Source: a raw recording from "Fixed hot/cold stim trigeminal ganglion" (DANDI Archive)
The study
Larval zebrafish were imaged by two-photon microscopy while flowing water was warmed and cooled in a fixed sequence, to study how neurons of the trigeminal ganglion (somatosensory neurons of the head) respond to hot and cold; the description also names the lateral hypothalamus.

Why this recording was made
It is one of many, with several planes per fish, each with its own run. Fish 79, 5 days old, nac -/-; Elavl3-H2B:GCaMP6s; plane index 2, aimed at the trigeminal ganglion, though neighbouring brain and ganglia may be in view. The nuclear sensor brightens as calcium rises. 'vglut' in the file name may mean an unlisted second label. Single grey panel, 0-1073 s, 198 frames, each averaging 13 raw frames (5.4 s), so faster events are blurred. Pixel 0.434 µm, field about 167 µm; fixed contrast, lightly smoothed, no motion or bleaching correction. Sideways or depth shifts can mimic activity. Water: about 25 °C at start, 19 at 78 s, 26 at 115 s, 31 at 163-175 s, 34 at 227 s, 32 to 322 s, 18-19 at 412-509 s, 25 at 542-627 s, 32 at 664-733 s, 25-26 at 809-868 s, 18-19 at 923-971 s, 29 at 1023 s, 26 at 1053 s, 32 at end.

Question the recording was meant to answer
Does fluorescence of nuclei in this plane change with water temperature, and if so, where and when?

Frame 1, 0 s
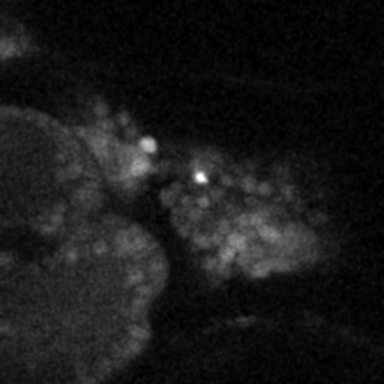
The trigeminal ganglion gathers the cell bodies of sensory neurons whose peripheral endings lie in the skin of the head and whose central axons enter the hindbrain. Here it is probably the large cluster of packed round nuclei lateral to the brain, separated from it by a dark gap; a smaller cluster pressed against the brain's edge may be part of the same complex or a neighbouring cranial ganglion. In other work, TRPV1 acts as a heat sensor in zebrafish (PMC12729289), and trigeminal neurons that carry Trpa1b respond to noxious heat above 37 °C even without that channel (PMC12633415); what senses cooling is less clear. Channel opening depolarises the neuron, voltage-gated calcium channels admit calcium, and the rise reaches the nucleus, where H2B-GCaMP6s reports it slowly, over seconds. Warming and cooling the water will show which neurons follow temperature, its rate of change, or neither.

At about 25 °C most ganglion nuclei are dim to moderate, as expected of neurons at rest. One large round nucleus on the edge of the smaller cluster is much brighter, and a compact, even brighter spot sits at the border of the large cluster. Either could be a neuron with high calcium, but strong expression, a dying cell or, for the smaller spot, autofluorescence would look the same. One frame cannot separate calcium from sensor amount, so this is only the baseline.

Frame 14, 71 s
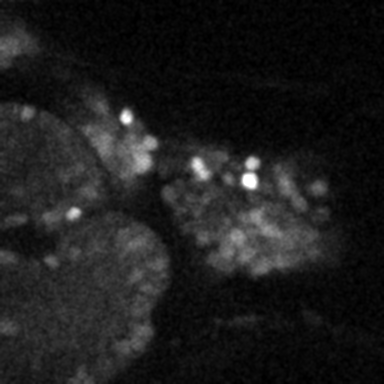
A few ganglion neurons are switching on as the water cools from about 24.5 toward 19 °C, which suggests a sparse cold-responsive subset. The lower of two nuclei at the upper edge of the large cluster begins to brighten by 33 s, when the water has fallen only to about 24 °C. By 49 s it is intense, and its partner and a nucleus at the upper edge of the smaller cluster have joined it. Two touching nuclei near the early bright spot follow by 71 s, with weaker rises at the ganglion's far end. Most of the packed ganglion stays steady, so a focus shift is unlikely to explain this.

The staggered onsets probably reflect different cold thresholds. The zebrafish genome lacks TRPM8, the mammalian cold channel (PMC4614861), so the transducer here is uncertain. Brain nuclei lining the dark cleft brighten only from about 65 s, near 20-21 °C, perhaps downstream of this input, though one cooling step cannot show that.

The bright spot of the first frame faded within about 20 s, so it was probably an ending calcium transient rather than a dying cell or autofluorescence. The large nucleus of the smaller cluster dimmed too, but the tissue settled in depth over the same seconds, so its fade is less certain.

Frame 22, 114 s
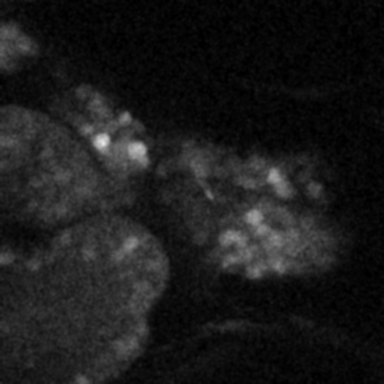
The cold-activated neurons shut off as the water turns from cooling to warming, and another neuron fires on the way up. Both ganglion pairs and the smaller cluster's upper-edge neuron are still bright at 76 s, near the 19 °C minimum. By 87 s all have dimmed sharply, and by 93 s most are near baseline, while surrounding nuclei keep their positions, so this is a genuine calcium decline. At 87 s the water is about 21 °C, colder than when the first of these neurons switched on, so they may signal falling temperature more than cold itself, although adaptation would look similar. The active brain nuclei fade too, consistent with sharing this drive. In the smaller cluster, the outer-edge neuron is brightest at 82-87 s, later than the others, though depth drift may contribute.

At 98-103 s, with the water back at 24-25 °C, an elongated nucleus at the touching pair's lower end flares after the pair itself has faded. It could be responding to rewarming, or firing spontaneously.

Between 98 and 109 s the fish or tissue also shifts in depth: the gap between brain lobes narrows, many ganglion nuclei vanish and a thin process or elongated nucleus appears. The bright nuclei at 114 s therefore cannot be read as warm responses.

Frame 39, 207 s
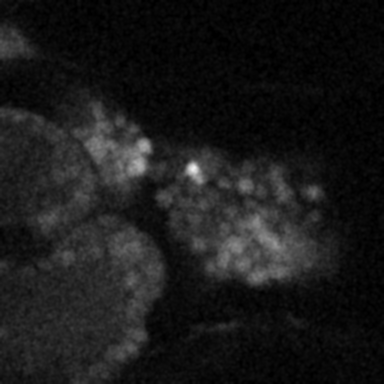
The neurons that brighten most clearly near 200 s are members of the cold-activated set, answering a brief dip inside the warming. As the water slips from 31.3 to 29.4 °C at 175-195 s, the lower upper-edge neuron climbs and peaks at 196 s. The touching pair's upper member climbs with it and is intense by 207 s, when warming has resumed; the lag probably reflects slow nuclear calcium. Both are far dimmer in other frames at matching depth, so calcium has truly risen. A slighter dip, from 26 to 25 °C, drew a weaker rise from the same upper-edge neuron at 136 s. A fall of only 1-2 °C may therefore be enough.

Warm responses are sparser. A neuron within the packed ganglion flashes in a single frame at 169 s, just after the water reaches 31 °C; a neuron beyond the upper-edge pair rises from 169 s, peaks at 180-185 s and fades by 202 s; and in the smaller cluster a rim neuron between the upper-edge and outer-edge cells is brighter at 185-196 s than at 120-136 s. Heat or spontaneous firing could explain these.

The tissue moves repeatedly in depth, but compared at matching depths most of the packed ganglion, the brain and the smaller cluster's brightest nuclei show no temperature-linked rise.

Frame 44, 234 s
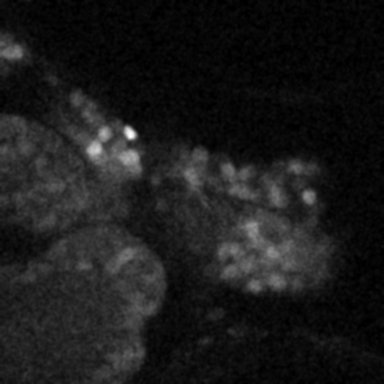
As the water climbs from 32 °C toward its 34 °C peak, the cold-activated neuron that answered the preceding dip shuts off and a few other neurons fire. The touching pair's upper member is still intense at 212 s, fades by 218 s and is dim by 229 s, as expected of a cell released from cooling, although the tissue is also drifting in depth, as the return of the thin process by 229 s shows.

The packed-ganglion neuron that flashed at 169 s brightens again at 218-223 s and fades by 234 s while its neighbours remain in view, so its calcium has twice risen briefly during warming. It may be a warm-sensitive neuron, or a touch-sensitive one excited by movements that warming provokes.

In the smaller cluster, a middle nucleus peaks at 218-223 s, and the rim neuron between the upper-edge and outer-edge cells then brightens from 229 to 234 s. At 25 °C, with the tissue at a matching depth, this rim neuron was only about a quarter as bright, so a real calcium rise linked to heat is likely. Its gradual rise contrasts with the packed neuron's flash, which suggests that the two do not share one drive. The brain shows no clear response.

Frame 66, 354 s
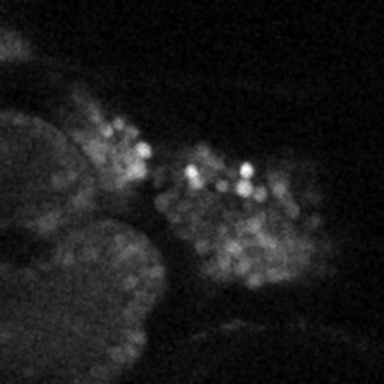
The cold-activated subset of the ganglion switches on again as the water begins to cool from 32 °C. The upper-edge pair starts to brighten at about 338 s, near 30 °C, and by 354 s, near 27 °C, both its members and the upper member of the touching pair are intense, at the positions active in the first cooling. They were modest at 272 s, when the surrounding nuclei lay at a similar depth, so calcium has truly risen. In the first cooling, from 24.4 °C, the same upper-edge pair began between about 24 and 23 °C. A start soon after cooling begins, whatever the temperature, favours detection of falling temperature, or a threshold reset by prior warmth, over a fixed cold threshold.

On the 32 °C plateau most of the ganglion stays quiet, arguing against a broad sustained heat response in this plane; the packed neuron that fired during warming flashes once more at 245 s. In the smaller cluster, the rim neuron peaks near 240 s and is only moderate by 272 s, although depth shifts contribute. The outer-edge neuron flares at 272 s, then fades before cooling, so it may fire spontaneously; its partial rise at 354 s is ambiguous. The brain shows no clear response yet.

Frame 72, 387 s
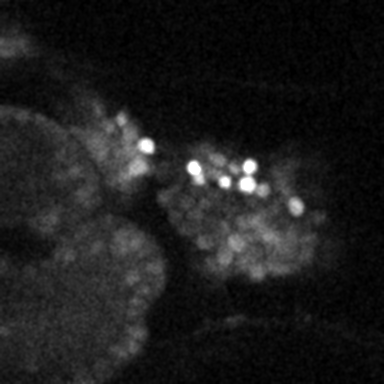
Continued cooling, from 27 to 22 °C, recruits more of the ganglion's cold-activated neurons while those already active keep their calcium high. The upper-edge pair stays intense throughout. In the touching pair, the upper neuron strengthens while its partner stays moderate. A neuron at the ganglion's far end starts to rise by 365 s and is bright by 376 s. Another, between the two pairs, climbs from about 370 s and is intense by 381 s. The outer-edge neuron of the smaller cluster also brightens steadily until about 376 s, well above its level on the warm plateau, which supports a cold drive there.

The packed ganglion stays dim and in place, so focus drift is unlikely to explain these rises. Staggered recruitment could let the number of active neurons encode the depth of cooling, though differing sensitivities to cooling rate or slow nuclear calcium signals could also stagger onsets. Holding near 18-19 °C should separate falling temperature from cold itself. The brain shows no clear response, so the late rises during the first cooling are not yet repeated.

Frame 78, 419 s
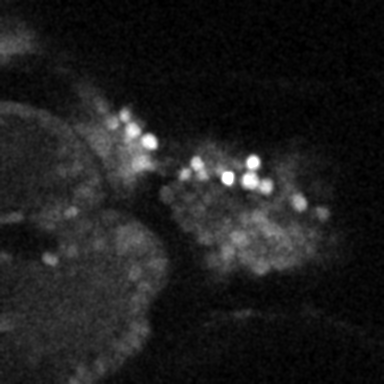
As the water reaches its 18-19 °C minimum, the ganglion's cold responses diverge. The neuron between the two pairs strengthens, and the upper-edge pair remains strongly active, although its lower member dims slightly by 419 s. The brighter neuron of the touching pair, near maximum at 387 s, weakens from about 403 s and is only moderate by 419 s, so it may adapt or follow falling temperature. A nucleus beside that pair appears from about 409 s, the upper-edge pair's outer neighbour brightens, and a second far-end neuron rises from about 392 s, suggesting lower thresholds. In the smaller cluster, a nucleus beside the bright outer-edge neuron joins by 409 s. Slight tissue drift may contribute to the weaker changes.

Sparse brain nuclei now respond late again: two near the dark cleft brighten by 398-403 s and fade after 409 s as cooling ends, while another, on from 403 s, persists. This repeat strengthens the link to cold, probably through trigeminal input, though arousal or movement could also drive them.

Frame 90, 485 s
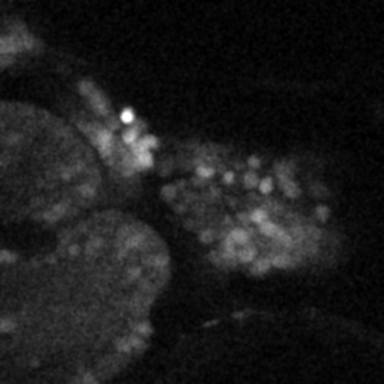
Held near 18-19 °C, most cold-activated ganglion neurons lose their calcium, at different rates. In the touching pair and the brighter far-end neuron, the signal drops by 430 s. The upper-edge pair's lower member is clearly weaker by 447 s and its partner by 458 s, while the neuron between the pairs declines from about 458 to 485 s. The upper-edge nuclei stay visible in place, so their declines are real; slight depth drift may exaggerate the touching pair's loss. Because cold persists, these neurons probably adapt or signal falling temperature. Many fade more slowly than on the first rewarming, so sensor decay alone is unlikely to set the pace.

The upper-edge pair's outer neighbour peaks near 436-441 s and fades only partly, suggesting slower adaptation. In the smaller cluster, the outer-edge neuron dims, but the upper-edge neuron, one of the first to fire in the initial cooling, climbs from about 430 s and stays intense from 458 s. That repeat makes sustained cold a likelier drive than chance firing. A third cell between them stays fairly bright, declining slowly. The brain nuclei active at 419 s are quiet by 436 s; brief repeated flickers, as at 474 s, show no steady cold response.

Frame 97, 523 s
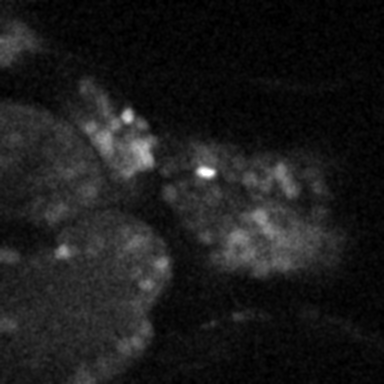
As the water turns from its 18.3 °C minimum at about 498 s and warms past 19 °C at 509 s, the ganglion neurons still active in the cold lose their calcium. The upper-edge pair's outer neighbour is moderate through 501 s and drops by 512 s, and the neuron between the pairs fades by 517 s. In the smaller cluster, the upper-edge neuron holds its signal until about 507 s, then dims but does not switch off by 523 s. That timing supports sustained-cold signalling there, although depth drift may exaggerate the losses.

The elongated nucleus at the touching pair's lower end goes the opposite way. It flares in the frame spanning 496-501 s, just as the temperature turns, eases by 507-512 s, then is intense at 517-523 s while its neighbours keep their places. It has the position and shape of the nucleus that flared at 98-103 s, in the first rewarming. The repeat makes a response to warming out of cold likely, though rebound after adaptation would look the same, and it is probably a different cell from the pair's cold-activated lower member.

Three brain nuclei brighten at 523 s, one by the cleft and two near the lobe edge, perhaps responding to warming, movement or arousal.

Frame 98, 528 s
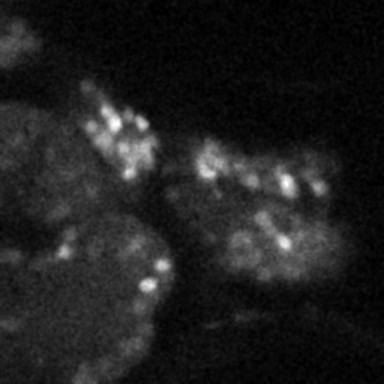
Midway through rewarming, at about 23 °C, small groups of neurons in both clusters and the brain brighten together, and the fish probably moves: the tissue jerks sideways by about 1 µm, against its slow drift. A burst of movement would explain the synchrony, with touch-sensitive neurons excited by it, but the same jerk brings other nuclei into view, so only part of the brightening is new calcium. The strongest case in the brain is the two nuclei near the lobe edge: already rising at 523 s, they brighten again in place while the cleft nucleus stays on.

In the ganglion, the packed neuron that flashed during the earlier warmings brightens again, together with a nucleus well beyond the upper-edge pair and another farther out. The upper-edge pair itself stays only modest, so the cold-activated cells are not clearly returning. At the touching pair, the flaring nucleus loses its intensity as a ring of neighbours appears around it, so refocusing may explain both. In the smaller cluster, several nuclei brighten while the upper-edge neuron fades further, consistent with losing its cold drive.

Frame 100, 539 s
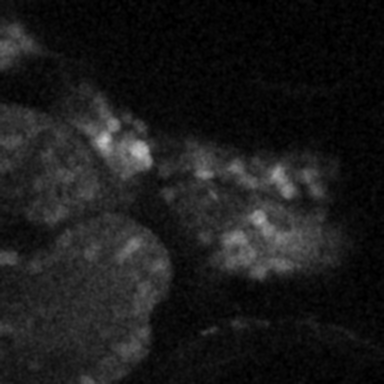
The brain neurons that fired during rewarming appear to be ending brief bursts as the water nears 25 °C. The cleft nucleus is lost by 534 s, and of the two near the lobe edge, one dims while its partner stays bright. Those two stay in place at 534 s, so their unequal signals probably reflect real differences in calcium. Because the water is still warming, this fits a transient response to warming, arousal or movement better than steady temperature coding.

The ganglion neurons at the upper edge and farther out also weaken slightly by 534 s, while the packed one stays bright. By 539 s the tissue has clearly shifted in depth: the brain gap narrows and the smaller cluster shows a different set of nuclei. The further loss of the lobe-edge and packed-ganglion signals therefore cannot be read as calcium shutting off, nor can the two newly bright groups in the smaller cluster be read as warm responses. No sustained warm response is established here.

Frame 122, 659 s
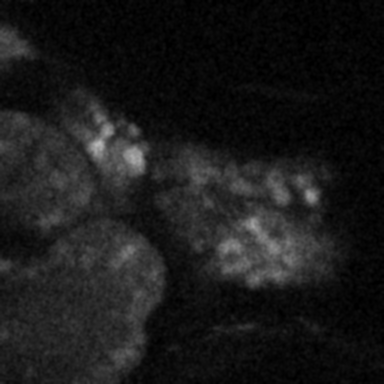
At a steady 25 °C and into the next warming, the ganglion stays largely quiet: the upper-edge pair is only moderate and the packed neurons show no broad rise, so the return toward about 32 °C again recruits no large warm-responsive population.

One neuron in the middle of the smaller cluster is the clearest exception. Its nucleus strengthens by 577 s, peaks at 583-588 s, stays bright to 621 s and is dimmer by 632-637 s, then rises partly again at 643 s and falls by 654 s. It fires at constant temperature and repeatedly, so intermittent spontaneous activity fits better than suppression by warming.

A brain nucleus by the dark cleft flashes in one frame at 643 s, as the water passes about 28 °C. It is the one that lit up during the rewarming at 523-528 s, on the opposite side of the cleft from the brightest nucleus seen in cooling, so it may follow warming or the movement and arousal that accompany it.

A far-end ganglion neuron is brighter from 599 s, before warming, and still bright at 659 s, so its calcium is not clearly tied to temperature. The tissue shifts depth again by 599 s and partly back by 659 s, so the smaller cluster's recovered nuclei cannot be read as warm responses.

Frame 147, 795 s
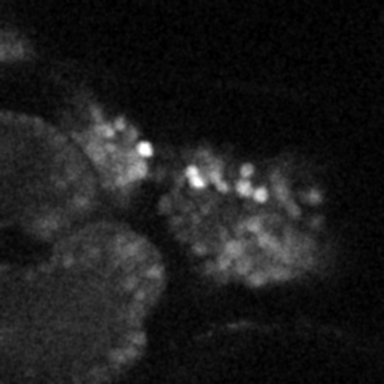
The ganglion's cold-activated neurons switch on again during mild cooling from 32 toward 26 °C. The touching pair, nuclei along the upper edge and the smaller cluster's upper-edge and outer-edge neurons strengthen between about 763 and 784 s, when the water is still 28-31 °C, and most are much brighter by 795 s, near 27 °C. Neighbouring nuclei stay in place over the last steps and the packed ganglion brightens little or not at all, so calcium has truly risen. This is stronger evidence that they signal falling temperature, or reset their threshold after warmth, than a fixed cold threshold. The brain shows no clear response, so its late cold-linked nuclei may need stronger cooling.

Earlier, as the water reached 32.5 °C at 664 s, at least three neurons of the packed ganglion flashed together for one frame, including the one that fired in the previous warmings. They were dim in adjacent frames and at matching depth later, so this is brief activity, from heat or from a movement that excites touch-sensitive cells. The smaller cluster's rim neuron, active during the previous heating, brightens again from about 670 s, peaks near 703 s and fades by 784 s as the water cools below about 29 °C. Being dim at 25 °C at matching depth, it is the best candidate here for sustained heat. The far-end ganglion neuron weakens irregularly after 703 s.

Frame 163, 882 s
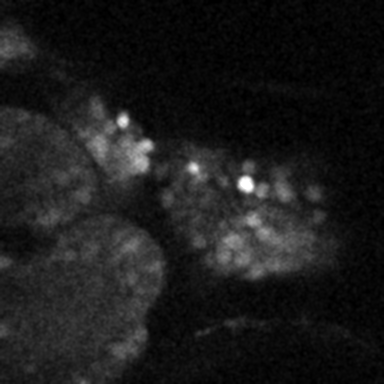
The ganglion's cold-activated neurons lose their calcium once cooling slows, and some fire again when it resumes. With the water drifting only from 25.8 to 24.6 °C between 809 and 868 s, the upper-edge pair's outer neighbour dims by 812-817 s, while the touching pair, the upper-edge pair and the smaller cluster's outer-edge neuron fade progressively through 839-855 s. Slight depth drift may exaggerate the touching pair's loss. The temperature is nearly constant, so this favours adaptation or sensitivity to falling temperature over a fixed cold threshold.

When cooling steepens after 868 s, the lower upper-edge neuron starts to rise at once, by 871 s and near 24 °C, and is intense by 882 s, when the touching pair's upper member also brightens at about 23 °C. The first was dim but in place at 855-866 s, so its calcium truly rose. Their neighbours stay dim, perhaps less sensitive or still adapted.

In the smaller cluster, the upper-edge neuron rises at 871 s together with the first ganglion neuron, after only a slight drift upward since 855 s, and strengthens by 882 s. That joint onset fits a cold drive, as in the earlier coolings. The brain and packed ganglion show no clear response.

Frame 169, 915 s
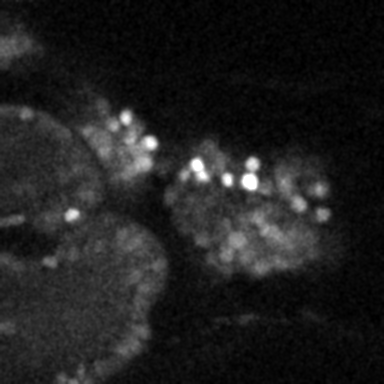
Further cooling, probably from about 24 toward 20 °C, recruits the ganglion's cold-activated neurons one after another. The lower upper-edge neuron stays intense, and its upper partner, dim at 882 s, joins it by 893 s, so that partner probably needed stronger cooling. The neuron between the pairs climbs from about 899 s and is intense by 915 s. The touching pair strengthens together from 910 s, as do the far-end neurons and the smaller cluster's outer-edge neuron. The upper-edge pair leads and the neuron between the pairs follows late, much as in the second cooling, which favours stable differences in cold sensitivity over random firing.

A nucleus beside the upper-edge pair brightens until 899 s, then fades, either as a brief transient or through a slight depth shift around 904 s.

In the brain, a nucleus by the cleft appears at 899 s and keeps brightening to 910 s, with weaker neighbours. Refocusing may contribute, but this third late brain response strengthens the link to cooling; arousal or movement remains possible.

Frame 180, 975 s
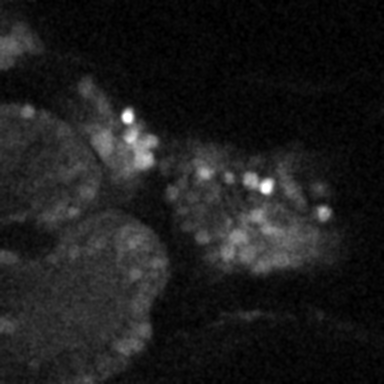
Held near 18-19 °C, the ganglion's cold-responsive neurons split again into adapting and sustained types. The brighter neuron of the touching pair stays intense through 942 s and drops by 948-953 s; the upper-edge pair's upper member fades over 942-953 s, its lower member only by 964 s, and the neuron between the pairs declines until 975 s. These losses occur before or just as rewarming starts, so they fit adaptation or falling-temperature detection. The upper-edge pair's outer neighbour does the opposite, climbing from about 926 s to intense by 964 s, after its brief rise early in this cooling. Its late, lasting rise repeats the second cooling, supporting slow integration of cold or a lower threshold. One far-end neuron also persists.

In the smaller cluster, the outer-edge neuron dims while the upper-edge neuron and the cell between them stay bright, as in the previous long cold. With an onset matching the cooling, the upper-edge neuron is now a good candidate for signalling sustained cold. The brain's cold-linked cleft nuclei fade by 937-948 s, but flicker again at about 959-964 s, so they are not purely driven by falling temperature. An elongated process sharpening at the far end indicates depth drift, which may exaggerate some losses there.

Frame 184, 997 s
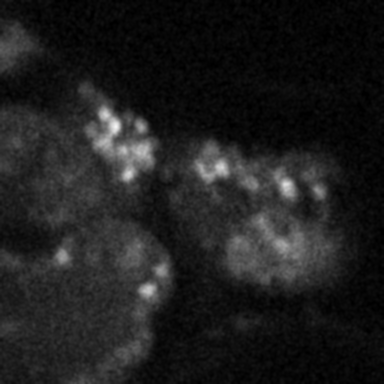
Rewarming from 18-19 °C shuts off the sustained cold neurons while activating others, much as in the previous cold-to-warm cycles. The upper-edge pair's outer neighbour and the smaller cluster's upper-edge neuron, both intense at 975 s, are much dimmer by 986-991 s, and the persistent far-end neuron fades with them. Surrounding nuclei stay in place, so calcium has probably fallen, as expected if cold was driving them.

The elongated nucleus at the touching pair's lower end rises at 980 s and is intense at 986-991 s, with the water at 21-24 °C. It has now flared in all three rewarmings from deep cold, at the same place and with the same shape, which makes a response to warming out of cold, or rebound from it, much likelier than chance firing.

At 997 s, near 26 °C, the tissue jerks sideways by about 1 µm and shifts in depth, so the newly bright ganglion nuclei are not clear calcium rises. A cleft nucleus and two lobe-edge brain nuclei light up, the same set as at 523-528 s and distinct from the cleft nucleus brightest in cooling. The cleft nucleus began faintly before the shift, suggesting recurrent drive from warming, or from a movement or arousal that warming provokes.

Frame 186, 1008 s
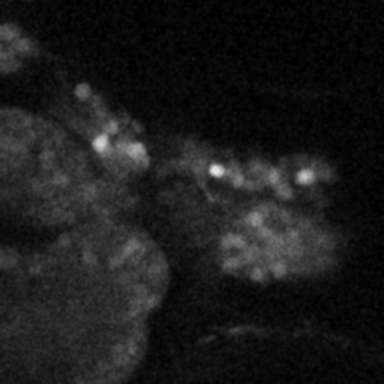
As the water climbs through 27-29 °C, a neighbour takes over from the neuron that flared at the start of rewarming. The bright nucleus at 1002-1008 s lies about 6 µm, roughly one cell, from the elongated nucleus of 986-991 s, and was the brightest of the ring seen at 997 s, so it is probably a different neuron. It also brightened at 528-534 s, in the previous rewarming, and is far dimmer in most frames at a similar depth, so its rise is probably real. The flaring neuron itself is lost from view, and its state cannot be judged.

The packed neuron that flashed in earlier warmings is again brighter at 1002 s than at matching depth and is back to baseline by 1008 s. A far-end nucleus brightens from moderate to intense by 1008 s. It also rose modestly at 550-561 s, near the end of the previous rewarming, so it may be joining during warming, although the tissue is moving in depth. The smaller cluster's two remaining bright nuclei carry that doubt more strongly.

In the brain, the cleft nucleus is lost by 1002 s and the lobe-edge pair fades through 1008 s, resembling the brief responses of the earlier rewarming. Because a jerk recurs at that phase too, the repeat may mark movement rather than temperature itself.

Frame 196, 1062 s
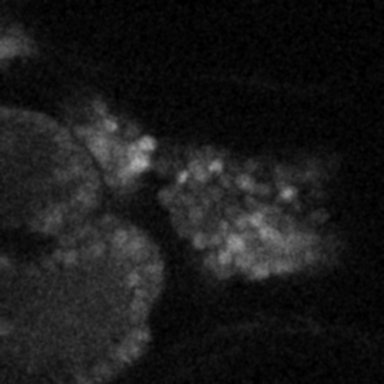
The neurons that fired during rewarming lose much of their calcium once the water settles near 29 °C. The neighbour of the touching pair falls from intense at 1008 s to dim at 1013 s, then stays moderate to 1040 s. The far-end neuron peaks at 1013 s, is weaker from 1024 s and is gone by 1046 s, although depth drift contributes to its loss. That fits transient responses to rising temperature rather than coding of steady warmth.

While the water slips back from 29 to 26 °C, two neurons brighten. In the smaller cluster, the middle neuron is intense at 1046-1051 s with its neighbours in place, so calcium truly rose; it also fired at constant 25 °C, so a spontaneous burst is more likely than mild cooling. The neighbour of the touching pair brightens again at 1051-1057 s, well above its level at similar depths. Having fired in warming too, it does not follow the direction of temperature change. The upper-edge cold neurons rise only slightly, partly because this depth shows them poorly.

By 1062 s, during the last warming, many packed nuclei and a different ganglion outline appear. This is a depth shift, so neither the new nuclei nor the dimming of the smaller cluster's neuron can be read as a warm response.

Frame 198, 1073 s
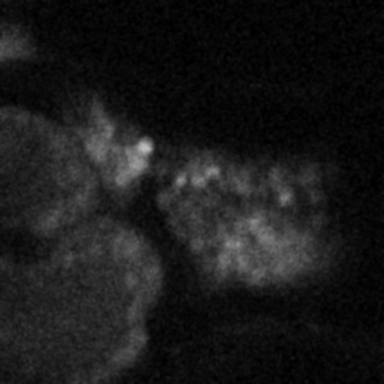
The ganglion shows no convincing new response as the water warms to about 32 °C at the end of the run. The packed neurons show no broad rise, and their nuclei and those along the brain's edge lose definition together by 1073 s, so the tissue has probably moved or changed depth again. At the ganglion's upper edge, one nucleus fades at 1068 s and reappears at 1073 s while its neighbour becomes clearer, more like refocusing than firing. The smaller cluster's outer-edge nucleus brightens somewhat, but its signal has followed depth throughout, so this is not a clear response to warming.

Across the run, the best-supported answer is that sparse neurons respond to cooling, most adapting and a few apparently sustaining activity in the cold. Warm-linked activity is rarer and briefer: one packed-ganglion neuron flashes during four warmings, a rim neuron of the smaller cluster is active only in the hottest phases at matching depth, and one neuron flares at each rewarming from deep cold. Different brain nuclei light up late in strong cooling and in warming, but movement or arousal could explain them.

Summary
Trigeminal sensory neurons carry signals from the skin of the head to the hindbrain, and H2B-GCaMP6s reports their activity slowly through nuclear calcium. In this plane, most of the packed ganglion shows no clear temperature response, while a sparse set of neurons along its upper edge and in the adjoining smaller cluster responds to cooling. They switched on in all four main coolings, staggered across cells, and two answered a dip of only 2 °C inside a warming (180-207 s). The lower upper-edge neuron began at about 24, 30, 29 and 24 °C, soon after each cooling started. In the two long coolings to 18-19 °C the upper-edge pair led and the neuron between the pairs followed. Most lost calcium while the water was held near 18-19 °C (430-485 and 948-975 s) or at 25-26 °C (812-855 s), as expected of adaptation or sensitivity to falling temperature. A few stayed active in the cold and faded around rewarming (501-523 and 986-991 s). Brain nuclei by the cleft brightened late, near 20-21 °C, in the three coolings toward 18-19 °C and not in the mild one, perhaps downstream of the ganglion. Warming recruited no broad population, only brief or single-cell activity.

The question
Partly answered. Nuclear fluorescence does change with temperature in sparse neurons of the ganglion and the smaller cluster, and cooling is the clearest driver: the same upper-edge and touching-pair neurons are bright at 71, 354, 795 and 915 s and dim at matching depths between. Warm-linked activity is less secure. The nucleus bright at 207 s belongs to the cold-activated touching pair. Better candidates are a packed neuron that flashed at 169, 218-223, 528-534, 664 and about 1000 s, a rim neuron of the smaller cluster active above about 30 °C (229-256 and 670-760 s), and a neuron that flared at each rewarming from deep cold. Tissue position itself follows temperature, moving by about 6 µm with a lag of 15-20 s, so any slow brightening must be compared at matching depth; the jerks at 528 and 997 s suggest that the fish moved. With one fish and one plane, the movie cannot give the fraction of responsive cells or prove the cause.

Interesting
1. Cold-activated neurons fire soon after cooling starts, whether from 24 or 32 °C. They may read the fall itself, or prior warmth may reset their threshold. I am confident of the activity, less of the mechanism. Cooling at different rates from different holding temperatures would separate these. The brain nuclei, by contrast, waited for about 20-21 °C each time.

2. The upper-edge pair adapts in the cold, yet its outer neighbour peaks late (441 and 964 s), and the smaller cluster's upper-edge neuron stays on; both fade around rewarming. Separate neurons may encode change and sustained cold. Confidence is moderate, since identity rests on position. Longer cold steps with volumetric imaging, then transcript labelling of the same cells, would test for two types.

3. Warming triggers brief, partly synchronous firing. Three packed neurons flashed together at 664 s, and an elongated nucleus at the touching pair flared in all three rewarmings from cold (98-103, 496-523 and 986-991 s). In another larva given the same sequence, several packed neurons flashed together on three warming ramps (about 158, 653 and 1013 s). Heat sensing, rebound from cold, or touch neurons excited by struggling would each fit; confidence in the events is fair, in the cause low. Repeating the steps in paralysed fish with a calcium-insensitive nuclear marker would tell them apart.

